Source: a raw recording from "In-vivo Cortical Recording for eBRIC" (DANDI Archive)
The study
The authors ask whether eBRIC, a red bioluminescent calcium indicator, can report sensory activity in the living mouse brain. Mice received AAV-hSyn-eBRIC in the whisker barrel cortex and a chronic cranial window, and were imaged under light isoflurane.

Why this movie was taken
It is one of several recordings from a session testing, by wide-field blood imaging, whether the injected region responds to electrical whisker-pad stimulation. Female mouse 582364L; label-free, not calcium. Top left: reflected light, vessels dark. Top right: its change (darker = more haemoglobin absorption), ±10.5%. Bottom left: laser speckle flow index, log scale (brighter = faster). Bottom right: its change (brighter = more flow), ±29.9%. Mid-grey is no change from each pixel's median over the clip, not from a pre-stimulus baseline. 117 frames, 1 s apart, 0 to 116 s; each averages four raw frames per signal. Flow has a 3-frame running mean, and its change is spatially smoothed. Motion is uncorrected, so small shifts may mark vessel edges. Stimulus times and spatial scale are not recorded; orientation may be rotated or mirrored. The clip was not selected for content and may be uneventful.

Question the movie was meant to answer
Do reflectance or blood flow change over the barrel cortex during the recording, and if so when and where?

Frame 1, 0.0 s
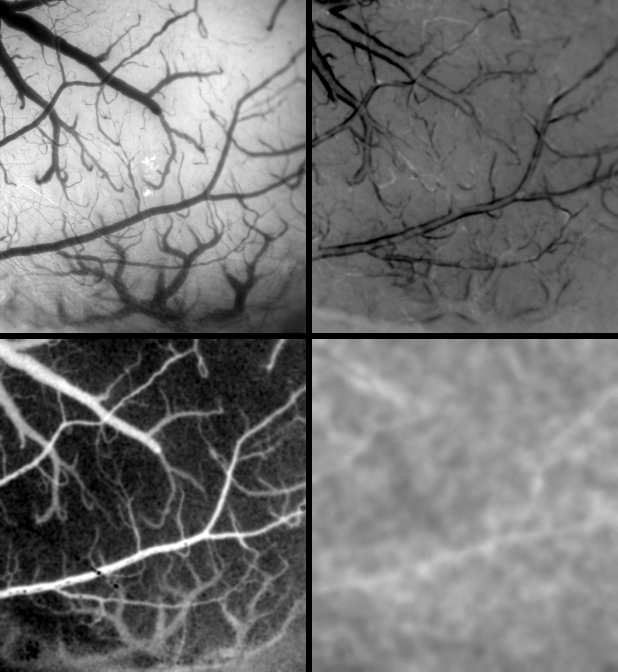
The pial vessels over mouse barrel cortex supply and drain tissue that normally receives more blood when its neurons fire. Active neurons and astrocytes signal to the smooth muscle and pericytes of arterioles, which relax within about a second or two; flow then rises, haemoglobin content changes, and more light is absorbed. The experiment asks whether whisker-pad stimulation evokes such a response in the injected region, though this movie does not say when stimuli came.

The long, smooth vessel with strong flow and the slim vessel that crosses a broad trunk are probably arteries. The broad, darker trunk, which thickens as its branches join it, and the stubby trees near the window edge are probably veins, whose deoxygenated blood absorbs more light. Every major vessel is perfused, and the parenchyma between them gives the low speckle index expected of capillary beds.

The cortex starts slightly above its clip median in both blood content and flow: reflectance is about 3% low across the tissue, and flow about 6% high, most clearly along the long artery. Dark lines run along both edges of that artery because its lumen is about 9% wider than its clip median; whole-field shifts are too small to explain this. No focal barrel-like patch stands out, so this looks like a widespread vascular state, perhaps spontaneous vasomotion or an anaesthesia-related shift, rather than a local sensory response.

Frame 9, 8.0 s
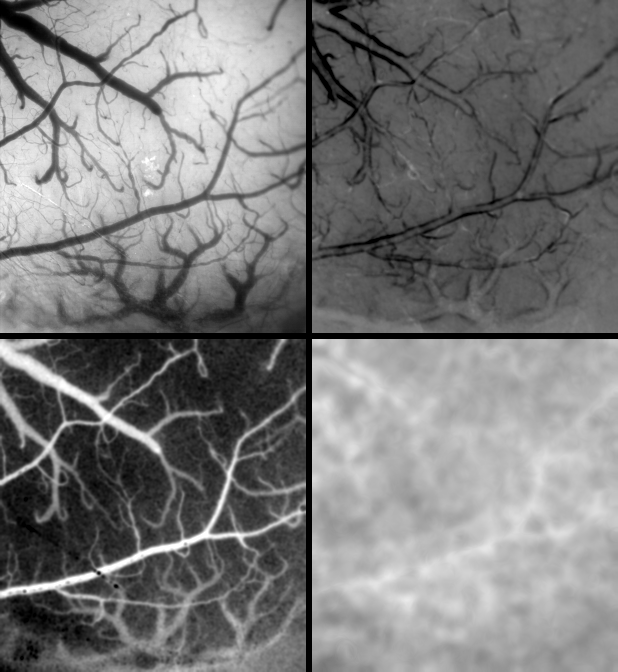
Cortical perfusion keeps rising, but the large arteries do not widen any further: over these eight seconds flow climbs from about 6% to 13% above its clip median, with a short dip at 4 s, and the parenchyma absorbs slightly more light. Flow was first raised mainly along the long artery and its ascending branch, but by 7 to 8 s the surrounding tissue and the area around the broad venous trunk are raised too. The long artery stays wide yet is not dilating, at about 9% above its clip-median width at 0 s and just over 8% at 8 s. Smaller arterioles have probably relaxed, lowering resistance and letting more blood fill the capillary bed, or arterial pressure has risen.

The stubby venous trees now stand out as paler than the darkening tissue around them. Faster flow may be washing deoxygenated haemoglobin out of these veins, but the illumination wavelength is not given, so this is a guess.

The rise is slow and nearly field-wide, with no barrel-sized focus, which still favours a spontaneous or systemic shift over a localised whisker response.

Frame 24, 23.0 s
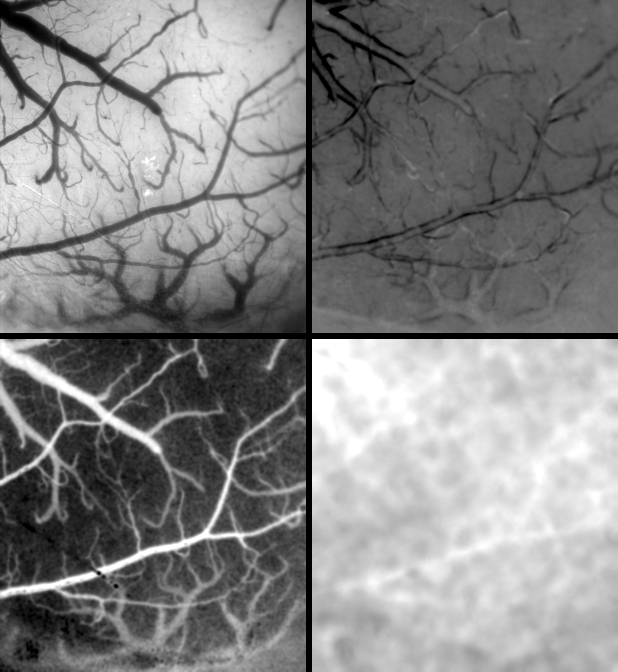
The cortical circulation gains more flow, holds it, and then surges. Flow climbs to about 17% above its clip median by 11 s, stays between about 14 and 18% until 21 s, and rises again to 20% by 23 s. This second rise adds about as much in the tissue between the vessels and around the long artery's ascending branch as around the broad venous trunk; the trunk's wide, draining end and the slim artery crossing it look strongest because flow there was already higher from about 10 s. Small arterioles may have relaxed across the field, or arterial pressure may have risen. The long artery does not widen with the surge: it narrows slightly, from about 8% to 7% above its clip-median width.

Blood content does not follow this last step. The parenchyma absorbs most at 20 to 21 s and by 23 s only about as much as at 8 s, while part of the trunk is paler relative to its surroundings. Faster throughput could be replacing deoxygenated haemoglobin as quickly as vessels fill, though the unknown wavelength leaves this a guess.

So even a rise favours a spontaneous or systemic change. A whisker response is possible, but no barrel-sized area separates from the rest and no stimulus time is known; brief tissue movement could also raise the speckle index.

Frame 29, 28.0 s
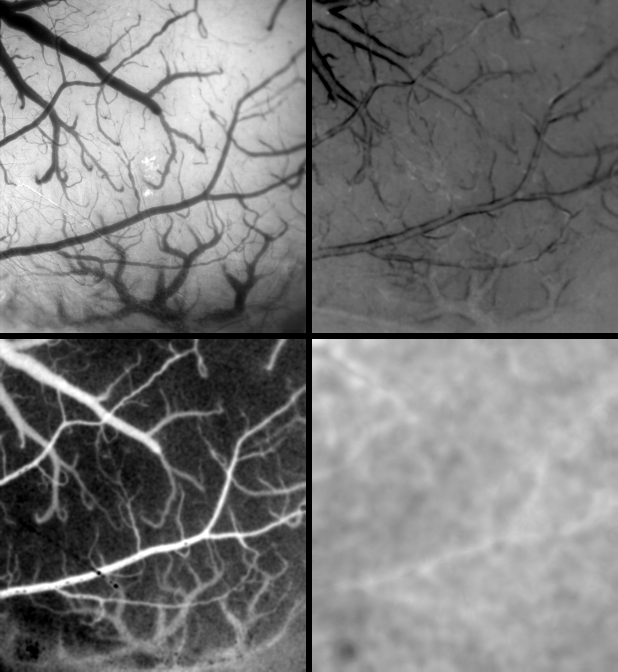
Cortical perfusion crests and then eases, so the second rise is a brief surge on an already raised level. Flow peaks around 24 to 25 s at about 22% above its clip median, strong along the long artery and its ascending branch as well as around the broad venous trunk. It then falls across nearly the whole cortex to about 10% by 28 s, staying above its clip median and highest along the arteries.

The parenchyma's absorption changes little as flow halves, and the long artery narrows only slightly, from about 7% to 6% above its clip-median width. The large arteries therefore stay fairly wide, and the surge may reflect a short change in blood pressure or in the tone of smaller arterioles. The trunk becomes less pale against its surroundings, as expected if washout of deoxygenated haemoglobin slackens, though the wavelength is unknown.

The surge and its decline are both broad, which gives little support to a barrel-restricted response, but vasomotion, a widespread response to stimulation and brief tissue movement remain possible.

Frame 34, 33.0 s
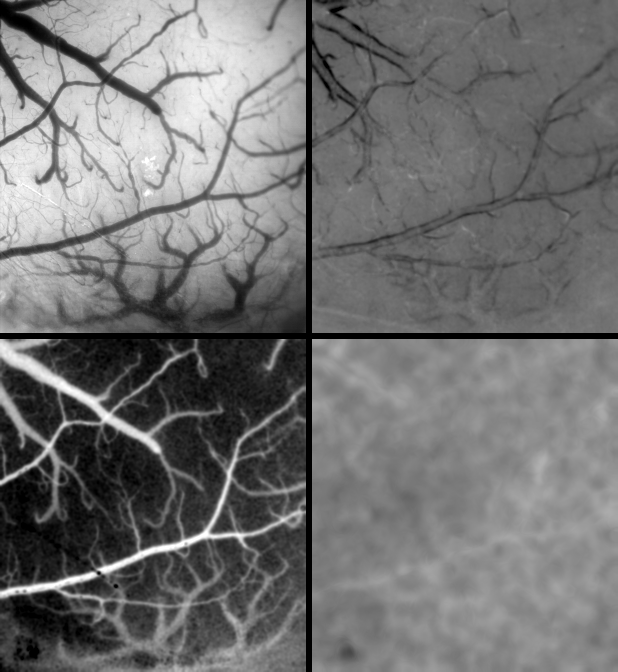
The dilated state is now unwinding: flow keeps falling over these five seconds and approaches its clip median across much of the cortex. The tissue between the broad venous trunk and the long artery falls furthest, by about 31 to 32 s, while the long artery and a short stretch of its ascending branch stay mildly raised.

Blood content now follows. The parenchyma absorbs less light than at 28 s, and the dark lines along the long artery fade, suggesting a slightly narrower lumen. Arteriolar smooth muscle is probably regaining tone, raising resistance so that the capillary bed receives and holds less blood. Blood content lags the fall in flow that began after 25 s, as expected if vessels empty more slowly than flow drops.

The stubby venous trees lose much of their pallor against the tissue, consistent with less washout of deoxygenated haemoglobin, though the wavelength is unknown. The broad, gradual decline still fits slow vasomotion or a systemic shift better than the end of a barrel-restricted response.

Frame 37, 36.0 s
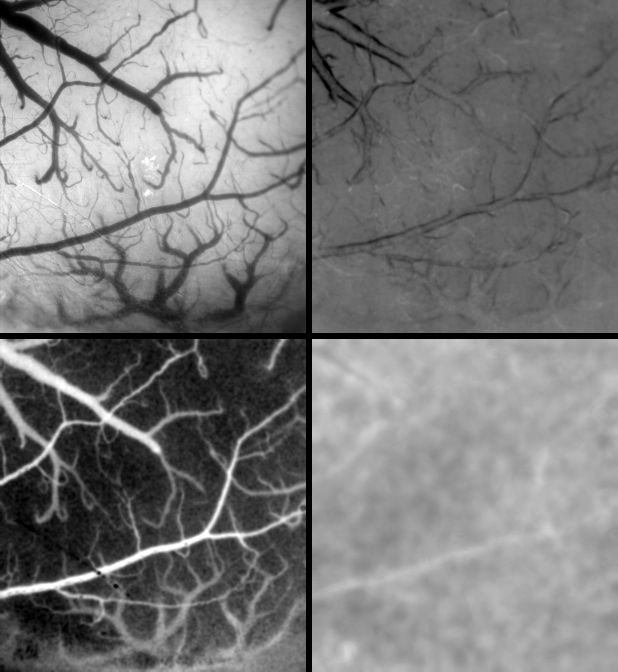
The fall in perfusion has reversed. Flow stays near 2% above its clip median through 34 s, then climbs across nearly the whole cortex to about 9% by 36 s, with the area around the broad venous trunk gaining most and the arteries standing above the tissue beside them. The long artery rises clearly along its length, and the slim artery near the trunk joins it, while the tissue between trunk and long artery rises less. Blood content turns up too, as the parenchyma absorbs more light at 36 s than at 33 s.

Lower downstream resistance or a rise in arterial pressure would raise flow in the large arteries in this way. The long artery itself does not widen; it narrows a little further, from about 5% to 4% above its clip-median width, so smaller arterioles may be relaxing instead.

The unwinding I described at 33 s now looks like a trough in flow rather than a return to rest. Repeated rises and falls fit slow vasomotion, known in anaesthetised cortex (PMC10942987), or systemic fluctuation, though repeated stimulation remains possible. No barrel-sized focus appears.

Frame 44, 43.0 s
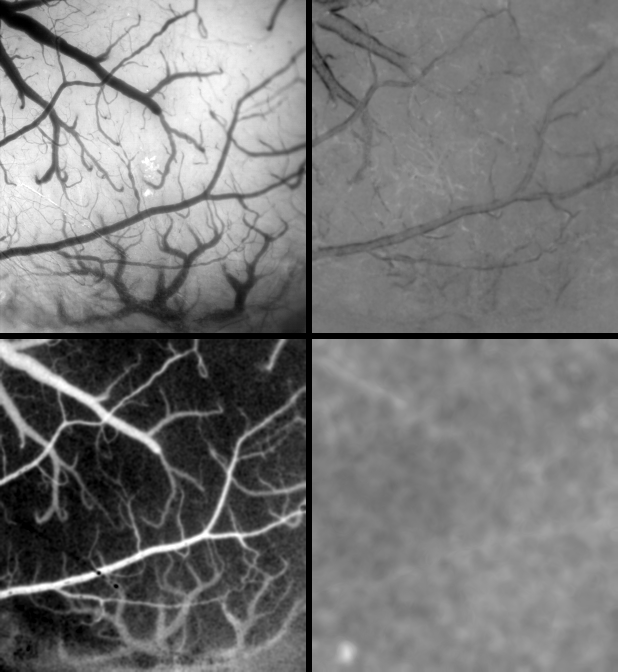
The renewed rise in perfusion proves short-lived: flow climbs until about 38 to 40 s, then falls across nearly the whole cortex, fastest from 41 to 43 s, to around its clip median. The long artery and its ascending branch stand out at 37 to 38 s, and the tissue around and beyond that branch joins them. The tissue between the broad venous trunk and long artery rises less and is lowest by 43 s.

The parenchyma also absorbs less light, clearly by 43 s, so its capillaries probably hold less blood. The long and slim arteries, however, now stand out as darker than the tissue across much of their width, because the tissue has emptied more than they have. The long artery's lumen narrows by only about 1% over the interval, too little to explain so quick a fall, so smaller downstream arterioles may have constricted or arterial pressure dropped.

This crest follows the last by about 14 s, which fits slow vasomotion, but two crests cannot establish a rhythm or exclude repeated stimulation. A small spot near the window edge, raised since 36 s, stays raised while flow around it falls, so it is probably an optical artefact rather than a barrel response.

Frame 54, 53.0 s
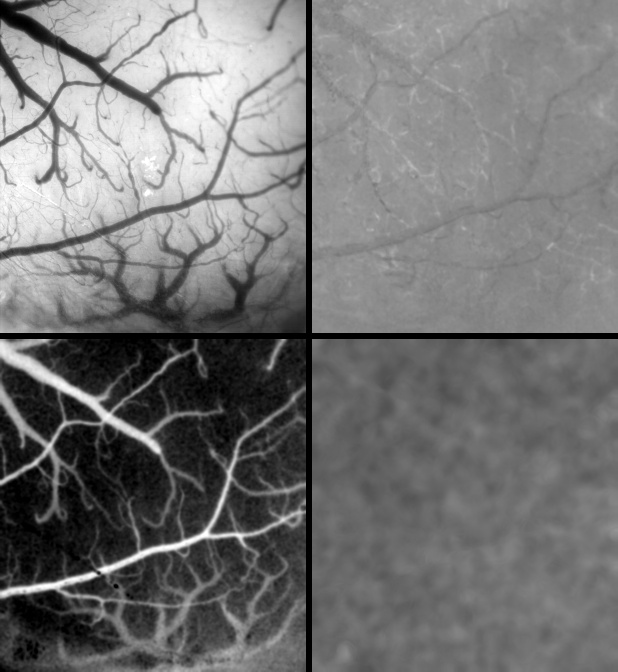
The cortical circulation goes through another brief perfusion crest and then drops abruptly to its lowest flow in the frames I have described. Flow stays near its clip median through 46 s, dips by 48 s, and is raised almost everywhere at 50 to 51 s, with the long artery and its ascending branch standing out. By 53 s it is about 5% below median across nearly the whole cortex, least so toward the far end of the long artery.

Blood content moves with flow: the parenchyma absorbs more light at the crest and less at 48 and 53 s. Many fine vessels and venous branches near the broad trunk turn pale by 53 s, suggesting that they hold less blood, though motion could add edges. The large vessels narrow as well, the long artery from about 3% to 1% above its clip-median width and the trunk similarly. That slow narrowing adds resistance, but the drop within two or three seconds needs a faster cause, such as constriction of small arterioles or a fall in arterial pressure.

The crests, now 13 to 14 s apart, fit vasomotion or a systemic rhythm, but regular stimulation remains possible. The window-edge spot has largely faded. No barrel-sized focus appears.

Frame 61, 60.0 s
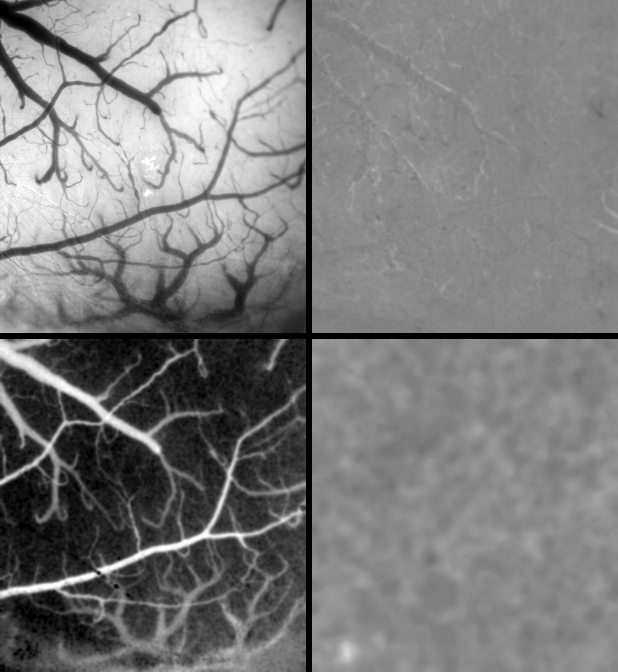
Cortical perfusion bottoms out and then recovers quickly. Flow keeps falling after 53 s to a new low at about 55 to 56 s, deepest around the broad venous trunk, then returns to around its clip median by 58 s and rises slightly above it by 60 s. The speed and near-uniformity of this recovery suggest a rebound in arterial pressure or a coordinated relaxation of small arterioles, rather than one barrel's territory responding.

Blood content recovers only briefly: the parenchyma absorbs more light at 58 s, then as little again by 60 s. At 58 s fine vessels between the end of the trunk and the long artery darken as a small cluster, and they fade by 60 s. This is the first focal candidate, but it appears as the whole field refills and flow there hardly differs from its surroundings. The long and slim arteries lose most of their contrast against the tissue as their lumens go on narrowing, by another 1% or so. The trunk's mainly one-sided pale edge at 60 s more likely reflects slight motion than narrowing.

The window-edge spot returns as flow recovers, so a local vascular contribution cannot be excluded, but it looks too isolated to count as a whisker response.

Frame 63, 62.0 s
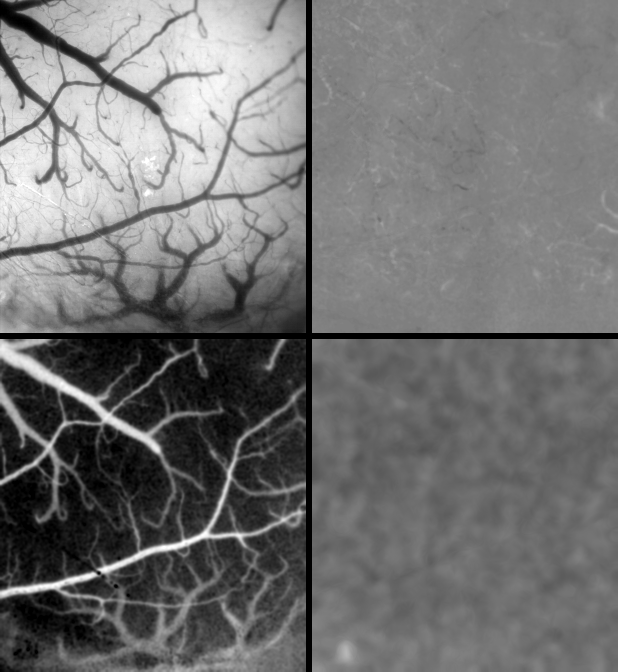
The rebound in perfusion ends almost at once: flow slips from slightly above its clip median at 60 s to about median at 61 s and below it across nearly the whole cortex by 62 s, including along the long artery. A fall this fast and broad suggests lower arterial pressure or coordinated arteriolar constriction, though the running mean blurs its onset.

Blood content does not yet fall with flow. The parenchyma absorbs as much light or slightly more, so its vessels probably have not emptied, a lag like that at 33 s. The fine vessels between the end of the broad venous trunk and the long artery darken again as a small cluster at 61 s and remain partly dark at 62 s. Flow there does not rise, so local blood pooling or slight motion is as likely as a whisker response.

The trunk's pale edge fades, which fits the motion reading.

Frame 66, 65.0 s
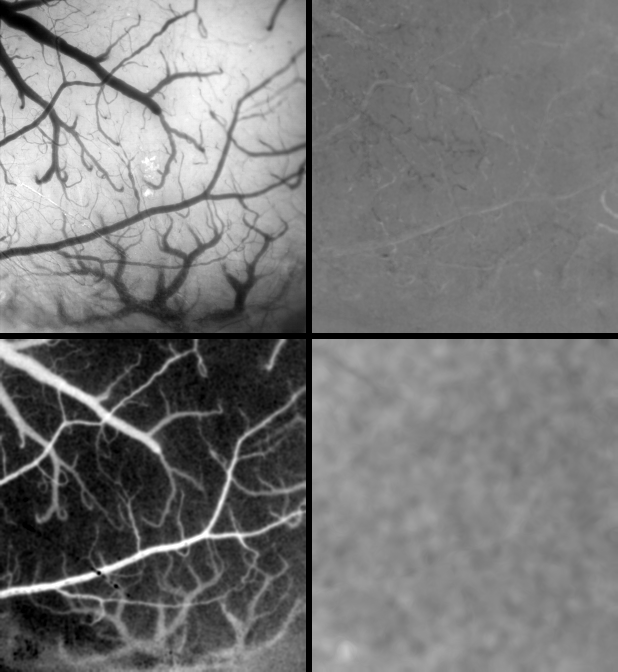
The cortical circulation rebounds again: flow slips to a trough at about 63 s, begins to recover at 64 s, and is above its clip median across nearly the whole cortex by 65 s, slightly more toward the wide, draining end of the broad venous trunk. So fast and broad a rise suggests recovering arterial pressure or coordinated relaxation of small arterioles.

Blood content rises with it. The parenchyma absorbs more light at 65 s, so its capillaries are probably refilling, while the long artery, its ascending branch and the slim artery turn paler than the tissue, reversing their contrast at 53 s. These arteries are now about 1% narrower than their clip medians, so they hold slightly less blood while the tissue gains it, though oxygenation could contribute at the unknown wavelength.

The dark fine-vessel cluster weakens at 63 s, then extends among the neighbouring venous branches by 65 s. Local filling is possible, but without a matching flow focus, a whisker response remains unproven. The last two troughs, only 7 to 8 s apart, weaken the idea of a regular 13 to 14 s rhythm.

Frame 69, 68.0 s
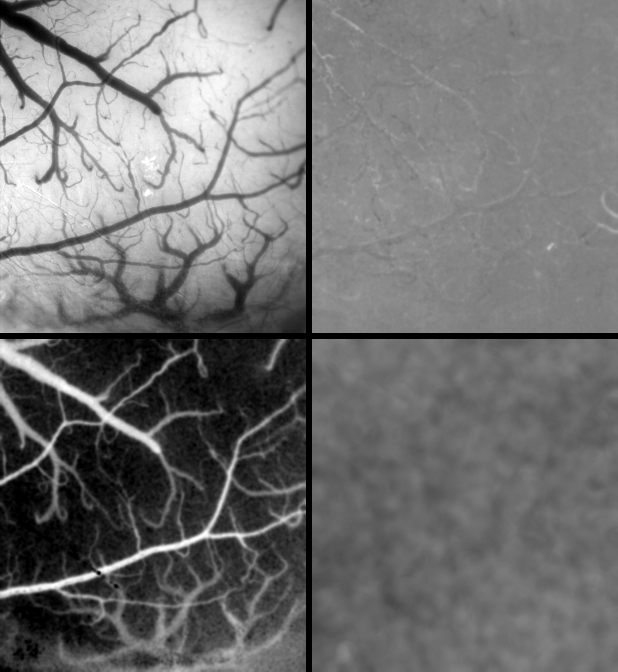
The cortical circulation completes another quick swing: flow crests at 66 s, is still slightly raised at 67 s, then falls about 5% below its clip median across nearly the whole cortex by 68 s. A collapse this broad within about a second or two suggests a drop in arterial pressure or coordinated arteriolar constriction, and its speed makes slow vasomotion alone less convincing.

Blood content moves with flow. The parenchyma absorbs most at 66 s and less at 67 and 68 s, so its capillaries are probably emptying. The long artery and its ascending branch, pale against the tissue at 66 s, lose most of that contrast.

The fine vessels and venous branches near the broad trunk, dark through 66 s, are largely pale by 68 s. My focal candidate thus follows the widespread cycle, weakening the whisker-response reading, although thin pale edges along the trunk suggest that slight motion contributes.

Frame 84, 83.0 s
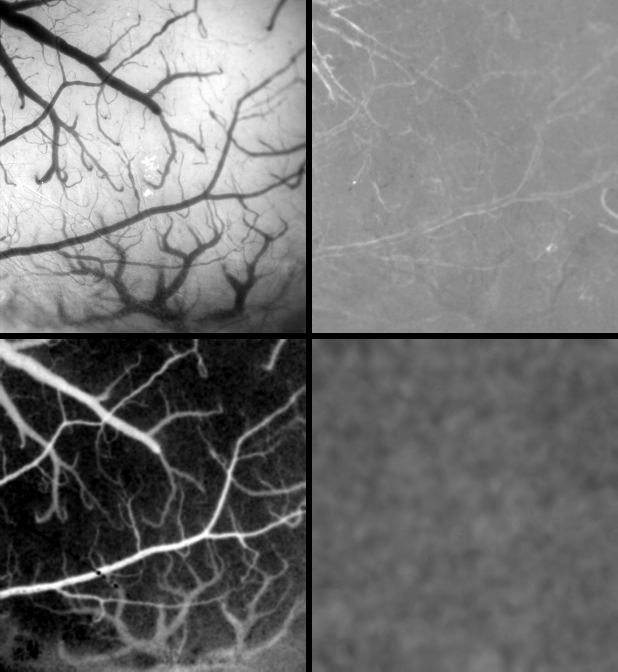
The cortical circulation has settled into a low-flow state while its large vessels go on narrowing. Flow stays below its clip median in the frames from 68 to 83 s, but swings within that range: it sinks to about 11% below by 70 s, partly recovers by 73 s, sinks as far again by 76 s, recovers to about 4% below by 79 s and eases by 83 s. These dips are nearly field-wide, which fits fluctuating arterial pressure or coordinated arteriolar tone.

Pale lines build along the long artery from about 76 s, and by 83 s they border both sides of much of it and extend onto its ascending branch, reversing the dark edges of the opening seconds. They mark a narrowing that has run steadily since the start: the long artery is now about 2% narrower than its clip median and about 10% narrower than at 0 s. Smooth muscle has probably regained tone, although lower pressure could also let the wall recoil.

The wide, draining end of the broad trunk and the neighbouring vein gain pale edges too as they narrow, probably because less blood distends them. No barrel-sized focus appears.

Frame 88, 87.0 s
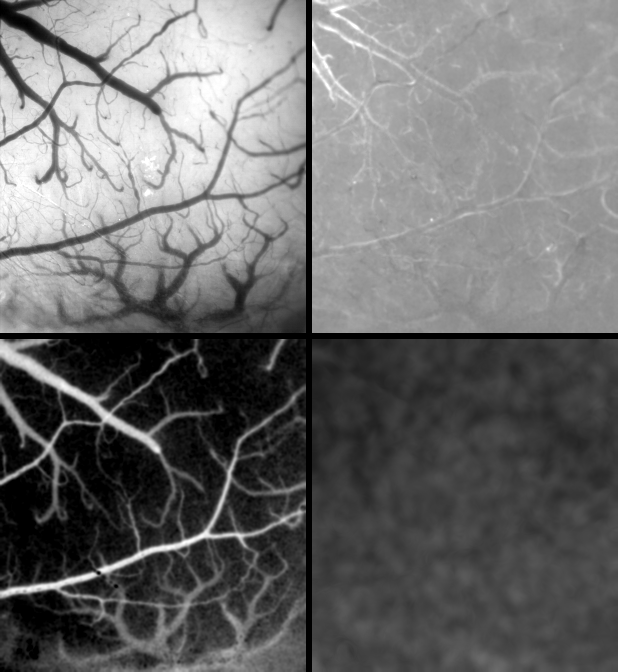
The cortical circulation drops deeper into its low-flow state. Flow holds through 84 s, then falls steadily from 85 to 87 s to about 15% below its clip median across the whole field, deepest around the broad venous trunk and the tissue beyond it, and somewhat less in the region of the long artery and stubby venous trees.

Blood content falls too, as the parenchyma absorbs less light by 86 to 87 s, so capillaries are probably emptying. The trunk, its side branch and the neighbouring vein gain stronger pale borders as the large veins narrow by another 1 to 2%. With less inflow, these compliant veins probably hold less blood and narrow passively.

The long artery, by contrast, keeps its width at about 2% below its clip median, so its own constriction does not explain this drop. Mixed edges beside its ascending branch and the slim artery are probably slight motion. A fall in arterial pressure or coordinated constriction of small arterioles fits better than a whisker response; no barrel-sized focus appears.

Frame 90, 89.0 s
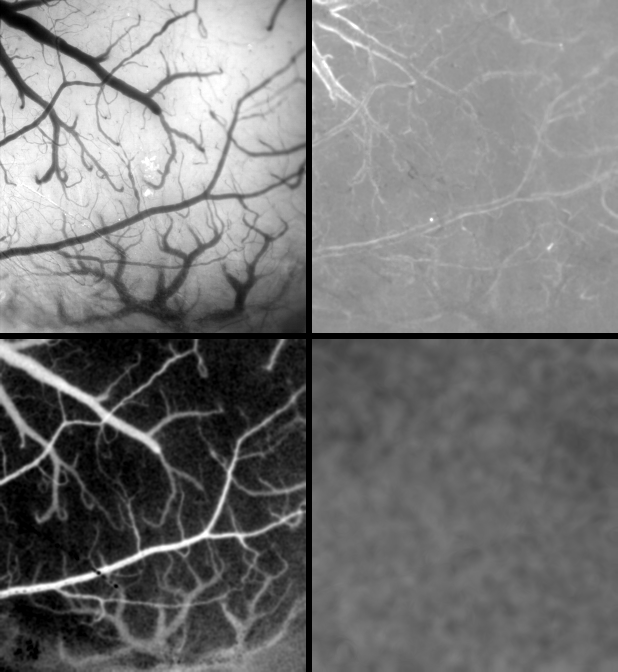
The cortical circulation starts to climb out of its deep low. Flow rises slightly at 88 s and more clearly by 89 s across the whole field, but stays below its clip median, with the territory around the wide end of the broad trunk and the tissue beyond it lagging behind the long artery's region. The parenchyma absorbs slightly more light by 89 s, so its capillaries are probably beginning to refill.

The large vessels do not relax with it. Paired pale lines border much of the long artery and now its ascending branch, and the artery is still 2 to 3% narrower than its clip median. The trunk and the neighbouring vein also keep their pale borders and narrowed lumens, so they probably remain underfilled.

Flow recovering while the arteries stay narrow fits rising arterial pressure or relaxing smaller arterioles. No barrel-sized focus appears.

